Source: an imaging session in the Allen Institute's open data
# When the moving background drops out, VIP cells fade in V1 and climb in area RL

A mouse rests in front of a dark screen. Every second and a half, moving dots fill the screen, but on about one trial in five only a small central patch of them appears. In primary visual cortex, the inhibitory cells that make vasoactive intestinal peptide (VIP cells) treat that trial as a loss of input and fade. In the rostrolateral visual area, imaged at the same moment, most VIP cells do the opposite. They climb until the full field of dots returns. When the mouse runs, their preference for the patch disappears, and a few of them change sides and favour the full field.

VIP cells are often pictured as a single broadcast line that tells the cortex the animal is alert. They do carry such a signal here. But they also differ from place to place in the sign of their visual response, in the direction of motion they favour and in how they respond to strong gratings. All measurements below come from one session in one mouse, with one imaging site per area. A difference between areas could therefore also be a difference between the parts of the visual field that the sites represent.

## The circuit and the experiment

Other work has established that VIP cells inhibit somatostatin cells, which in turn inhibit pyramidal neurons. Active VIP cells can thus release the local circuit from inhibition. Somatostatin cells inhibit VIP cells in return, so the two compete. In primary visual cortex (V1), high-contrast gratings favour the somatostatin side and faint gratings favour the VIP side (Millman and colleagues, eLife, 2020). Running raises VIP activity, most clearly when the stimulus is small (Dipoppa and colleagues, Neuron, 2018).

This adult male mouse expressed the calcium indicator GCaMP6f in its VIP cells. Four areas were imaged together for 69 minutes, each at two depths between about 110 and 230 micrometres. They yielded 84 distinct, active cell bodies: 20 in V1, 24 in the lateromedial area (LM), 25 in the posteromedial area (PM) and 15 in the rostrolateral area (RL). Activity is given as ΔF/F, the percentage rise in a cell's fluorescence above its resting level.

The mouse had no task and was free to run, which it did for about 6% of the time, mostly near the end. It first saw twelve minutes of small gratings for mapping, then two minutes each of full-screen gratings, plain grey and black. Then came 2,024 one-second dot trials separated by half a second of darkness. Of these, 396 showed a wide field of dots, 396 showed a central patch about an eighth as wide, and 1,232 showed the patch covering the centre of the field and moving in a different direction. Coherence, the share of dots moving together, was 0, 60 or 100%. There were no blank trials, so dot responses are measured against the patch alone unless stated otherwise. Direction names assume the usual orientation of the screen beside the eye.

## RL cells ramp up when the wide field is missing

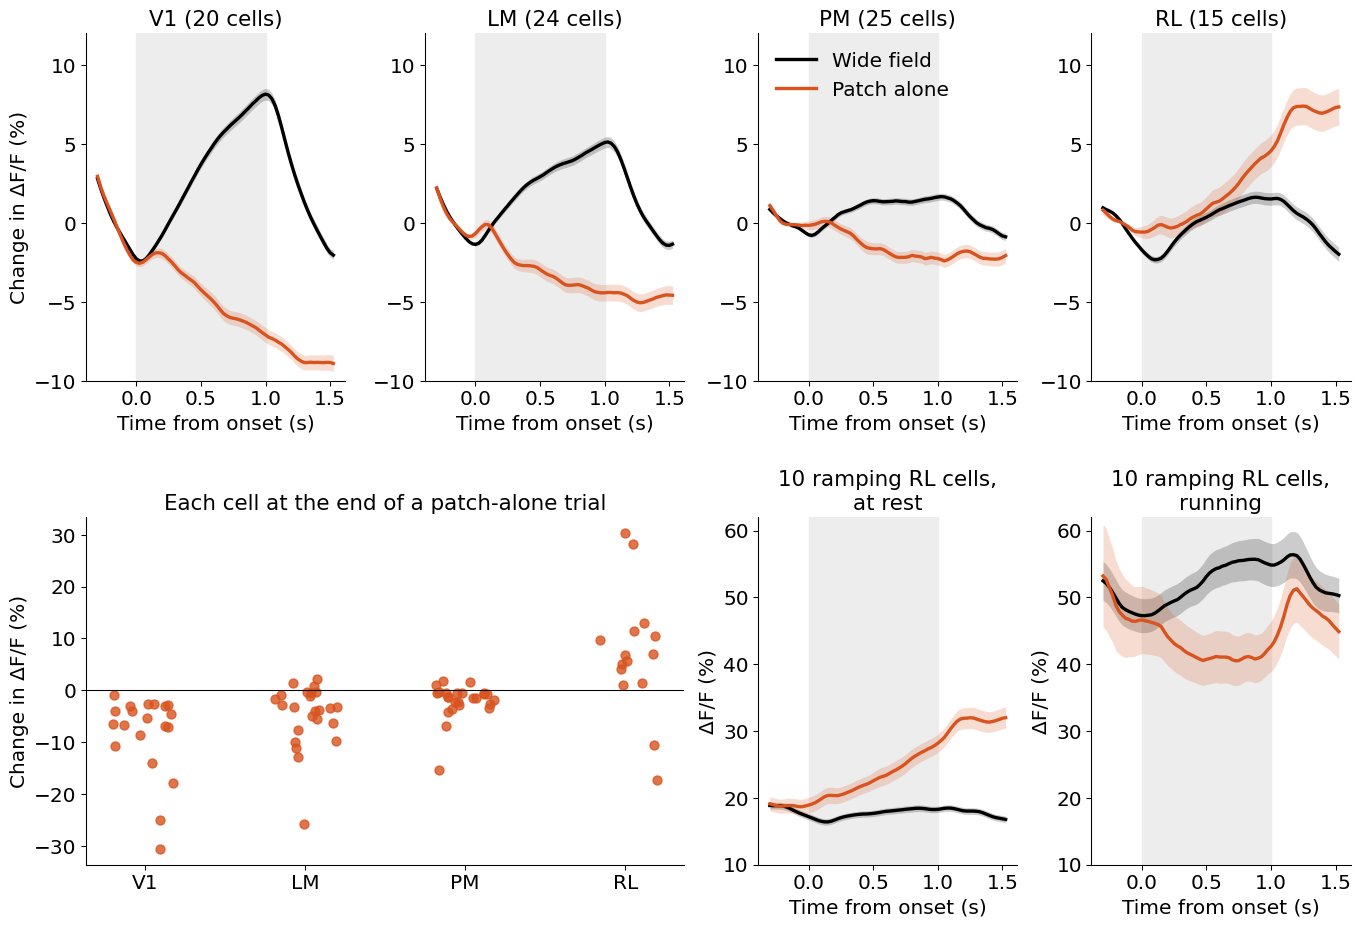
The upper row shows the average cell in each area while the mouse rested; grey shading marks the dots. On patch-alone trials, V1, LM and PM mostly continue to decay from the previous wide field. RL rises. Ten of its 15 cells, drawn from both depths, climbed reliably on these trials. Only one of the 69 cells in the other areas did so.

The ten cells gained between 5 and 30% ΔF/F, 13% on average, against no gain when the wide field was shown. They reached half of that rise at about 0.8 seconds, stayed high after the patch vanished, and turned down only when the next trial began. As a group they rose on 73% of 278 resting trials and were indifferent to the direction of the patch.

Movement does not explain the ramp, which was 15% on trials when the wheel was almost perfectly still. The pupil widened by about 30% during these dim trials, but the ramp was slightly smaller when it widened more (rank correlation −0.24). Darkness alone may not be enough either. The same cells did not ramp on the one occasion when the screen went from grey to black, although the mouse may have been drowsy then.

The ramp resembles the one that VIP cells show when a familiar image is omitted from a regular sequence in trained mice (Garrett and colleagues, eLife, 2020). It need not signal a broken expectation. It averaged 14% over the first ten such trials and did not grow over 50 minutes, ending at 7% in the last quarter. A study of passive mice has likewise argued that such ramps are a recovery from the preceding stimulus (Huang and colleagues, Science Advances, 2026).

The probable mechanism is release from inhibition: each wide field recruits inhibition onto these cells, and a missing field lets it wear off. Four RL cells also rebounded 0.2 to 0.35 seconds after an ordinary wide field ended, which fits. The patch may contribute a slow excitation that the surrounding dots normally suppress. Without blank trials, those two accounts cannot be separated.

## Running tips RL towards the wide field

Running raised activity in 75 of the 84 cells and lowered it in very few, taking the population average from 10% during rest late in the session to 37%. That much is expected. It also enlarged the wide-field response, from 9% to 18% in V1, from 7% to 23% in LM and from 2% to 11% in PM.

In RL it changed the sign of the average response, as the two lower right panels above show. At rest, the ten ramping cells were 7% less active during the wide field than during the patch alone. During running they were 11% more active. This was not simply a change late in the session, because resting trials from the same late period kept the original sign, at 4% less.

The cells did not change as one. Half of the running figure came from a single cell that favoured the wide field even at rest, and ramped only as the patch ended. Three or four others reliably changed sides. The remainder, including one of the two with the largest ramps, showed no reliable preference while the dots were on. The running sample is small, with 116 wide-field and 36 patch-alone trials from a handful of bouts.

A plain increase in gain cannot reverse a preference. A plausible explanation is that the wide field delivers both excitation and inhibition to these cells. At rest inhibition wins, and running shifts the balance. Active VIP cells might hold down the somatostatin cells that would have inhibited them, but in V1 running actually strengthens somatostatin responses to large stimuli (Dipoppa and colleagues). Stronger excitation is therefore at least as good a guess. No somatostatin cells were recorded here.

## Elsewhere, wide-field dots build activity slowly

The wide field excited all 20 V1 cells, 22 of 24 LM cells and 21 of 25 PM cells, compared with 4 of 15 in RL. Average responses were 10% in V1, 8% in LM and 3% in PM. The patch alone did little. Starting from the low level left by a previous patch-alone trial, V1 cells rose by less than 2% for another patch and by 10% for a wide field.

These responses accumulate. The typical well-driven V1 cell took about 0.48 seconds to reach half its peak, a time that includes the lag of the indicator, and was still rising when the dots stopped. LM and PM cells took 0.40 and 0.38 seconds. The differences were not reliable, so there is no sign of a sequence running from V1 outward.

V1 also accumulated across trials. Its response late in the stimulus was 8% for the first wide field after a patch-alone trial, then 9%, 12%, 13% and, from the fifth in a row onward, 15%. Each figure is relative to patch-alone trials with the same history, so leftover fluorescence is not the explanation. Repetition strengthened these cells over about six seconds, where adaptation would have weakened them. They may be gradually winning their contest with somatostatin cells. Light adaptation in the retina, or an indicator that reports more strongly once calcium is raised, could also contribute.

## The cells care about coherence, and the sites differ in favoured direction

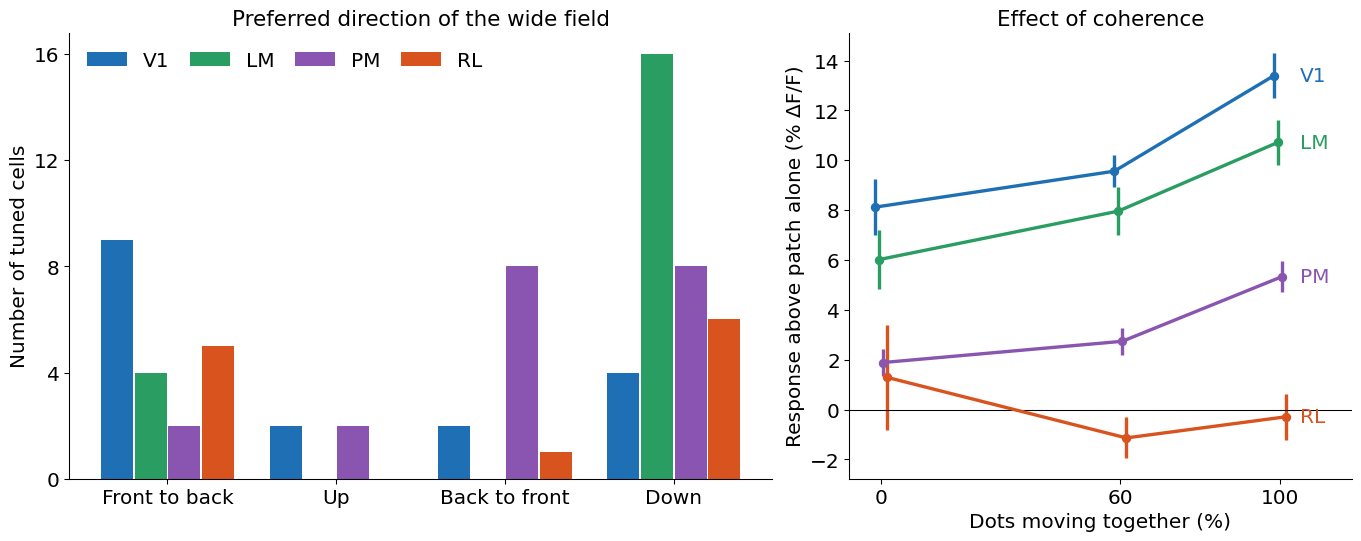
Part of the dot response could be a response to light, since the dots brighten a dark screen. Incoherent dots indeed gave 8% in V1, 6% in LM and 2% in PM. But fully coherent dots, with the same light output, gave 13%, 11% and 5%. Most of that gain came above 60% coherence. Raising coherence from 60 to 100% increased the response of 36 cells, including 15 of the 20 in V1, and lowered it in only three, all in RL. The pupil constricted equally at those two coherences.

Direction mattered to 69 of the 84 cells. Among the four main directions, 34 preferred downward motion, 20 front-to-back, 11 back-to-front and only 4 upward. The preferences were sorted by site far more than chance would allow. In V1, 9 of 17 tuned cells preferred front-to-back motion, the flow that a mouse sees when moving forward. In LM, 16 of 20 preferred downward motion, and the average response to it was twice that to back-to-front motion (11% against 5%). PM split mainly between downward and back-to-front, and RL between downward and front-to-back.

These are biases within broad responses. Direction accounted for only about 2% of a typical cell's variation from trial to trial, and 43 of the 69 cells kept exactly the same favourite in both halves of the dot trials. The eye drifted slightly with the dots, but the V1 and LM biases remained in the resting mouse after allowing for that drift, eye position and pupil size.

The V1 result resembles, in milder form, the front-to-back bias that Millman and colleagues found with faint gratings. The LM result suggests that this bias is not a rule for all VIP cells. Most likely each cell pools nearby excitatory neurons and inherits whatever imbalance they have. Sensitivity to coherent motion is known to vary both between and within mouse visual areas (Sit and Goard, Nature Communications, 2020).

## In V1, the background lets the patch matter

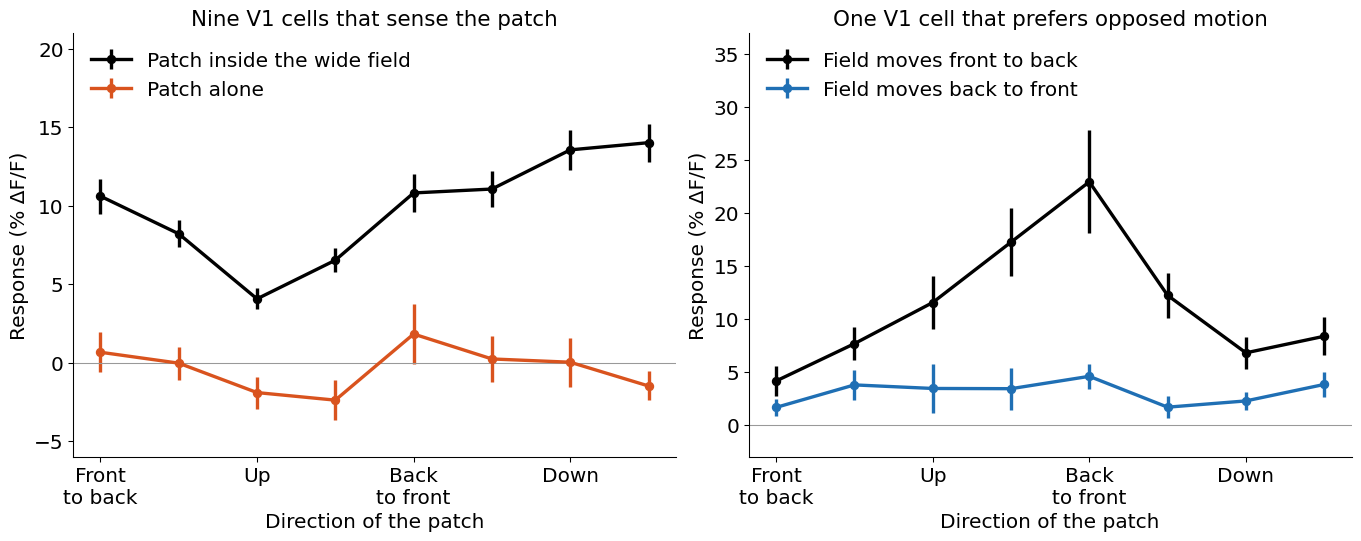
Although the patch alone hardly excited V1 cells, its direction strongly shaped their response to the wide field. Nine of the 20 V1 cells were sensitive to the direction of the embedded patch. Their response averaged 14% when it moved downward and 4% when it moved upward. The field without a patch gave 13%, so the main effect was a loss with upward motion. Eight of the nine preferred downward or obliquely downward patch motion, even though front-to-back was the commonest V1 preference for the field. No cell in the other areas showed such sensitivity. That is probably geometry: several V1 cells were sensitive to small gratings near the screen centre, whereas the clearest LM receptive fields lay 30 to 45 degrees away.

With the patch alone, no cell was reliably tuned. There were fewer such trials, but the effect was smaller as well as harder to detect. Across all V1 cells, the best and worst patch directions differed by 4.8% with the field present, on trials not used to choose them, and by 1.2% without it. The field probably lifts the cells above threshold, where a local input can push their firing up or down.

One might expect VIP cells to flag a patch that moves against its background, and so help an object stand out. As a population they did not. No area responded reliably more to opposed motion than to uniform motion, once the separate preferences for patch and field were allowed for. Only two cells, both in V1, were reliably sensitive to particular combinations. The one shown on the right gave 23% when a back-to-front patch moved against a front-to-back field, and 4% when everything moved front-to-back.

## V1 and LM cells are quiet during strong gratings and surge afterwards

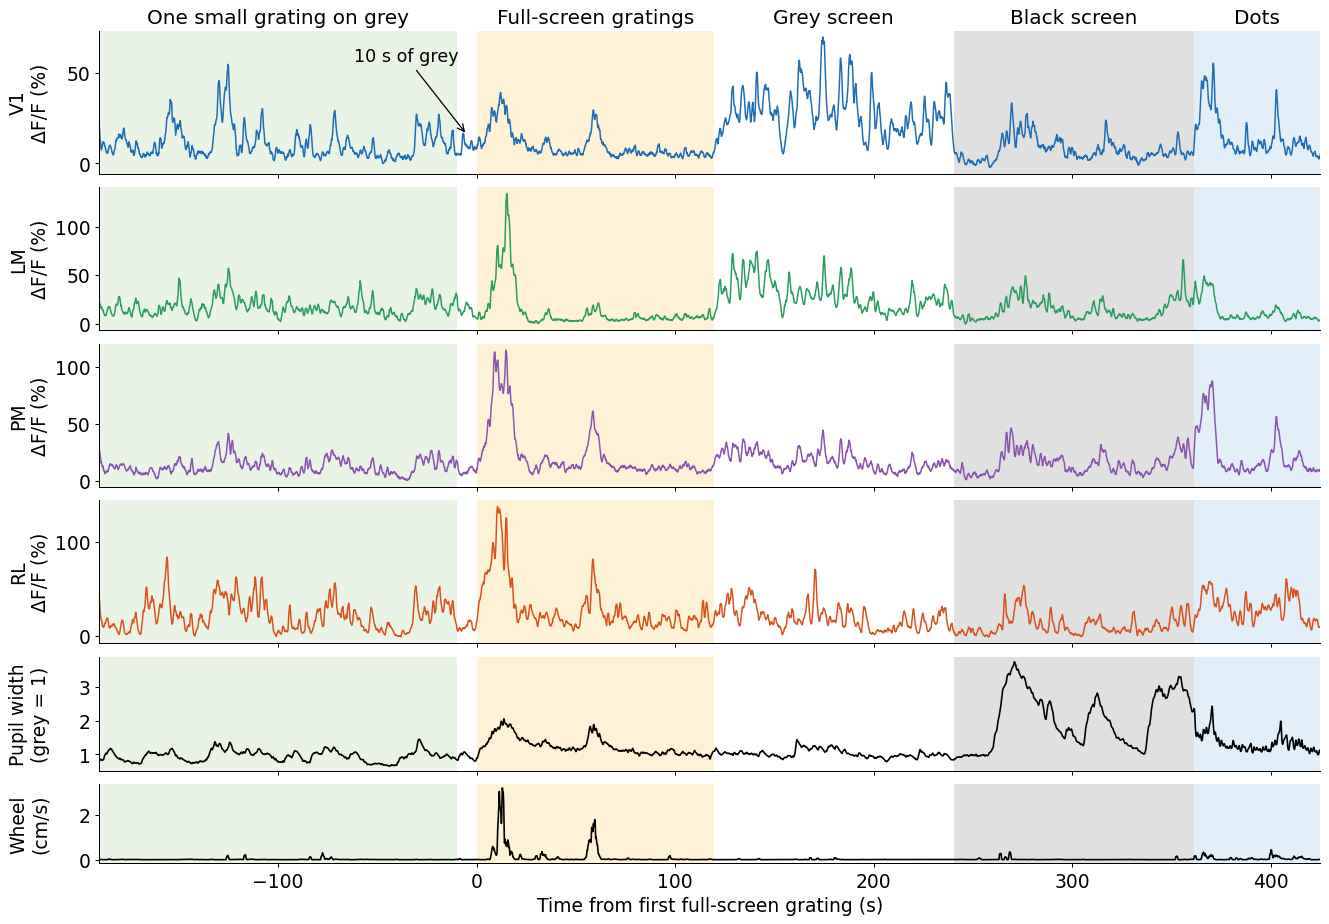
In the resting mouse, the highest sustained activity in V1 and LM came on the plain grey screen that followed the full-screen gratings. V1 cells averaged 7% during the gratings, 29% on grey, 8% on black and 16% in the first ten minutes of dots. LM cells averaged 7% during gratings and 30% on grey. Grey exceeded gratings in 43 of the 44 cells in these two areas, although the pupil was slightly smaller on grey. PM changed less, from 14% to 18%, and RL hardly at all.

Grey alone may not explain that high level. In ten seconds of grey just before the gratings, V1 cells averaged only 9% and LM cells 13%. During mapping, with one small grating at a time on grey and a pupil of the same size, they averaged 13% and 17%. Suppression by strong gratings is known, and the surge may be partly a rebound from two minutes of it.

Cells in all four areas were low for almost the first 20 seconds of black, with V1 at 2%. Darkness need not be the cause. The fall began a second or two before the screen changed and, oddly, the pupil did not open, so the mouse may have been drowsy. It then widened more than threefold and VIP activity returned. With a wide pupil in the dark, V1 cells reached 11%, close to their level during mapping, while PM cells reached 23%, above their level on grey.

The start of the gratings also split the areas. In the first six seconds, as the pupil widened but before the wheel moved, RL cells rose by 44% and PM cells by 20%, while V1 cells rose by 3%. In the bout of movement that followed, the median RL cell reached 76% and the median V1 cell only 10%, although four V1 cells responded strongly. An earlier bout, without full-screen gratings, had taken the median V1 cell to 41%.

A reasonable guess is that strong gratings recruit inhibition that keeps arousal from driving most V1 VIP cells, while PM and RL cells follow arousal more directly. Each block occurred only once, so these comparisons are weaker than those among the dot trials.

## A shared signal, with local groups inside it

Across repeats of the same dot stimulus, the cells waxed and waned together. One common fluctuation carried 33% of their trial-to-trial variation. The average correlation was 0.35 between cells in the same area and 0.25 between areas, where chance is near zero. In the resting mouse, with the effects of pupil size, small movements and slow drift set aside, the values were still 0.26 and 0.14. Cells at different depths in one area correlated at 0.22, even when more than 100 micrometres apart sideways, so the local excess is not just light shared between neighbours.

RL again stood apart. Its cells correlated with each other at 0.23 but with the other areas at only 0.10, compared with 0.16 among V1, LM and PM. Five of the ten ramping cells were almost independent of the other areas, with correlations of 0.06 or less, yet correlated with their RL neighbours at 0.20 to 0.27.

The widespread part probably reflects a common modulatory input, such as acetylcholine, that pupil and wheel track only imperfectly. The local part probably comes from shared excitatory neighbours. If VIP cells release their surroundings from inhibition here as they do elsewhere, then in this resting mouse a moving background was loosening inhibition in V1 and LM, and its absence was loosening inhibition in RL. Recordings of the target cells would be needed to show that.

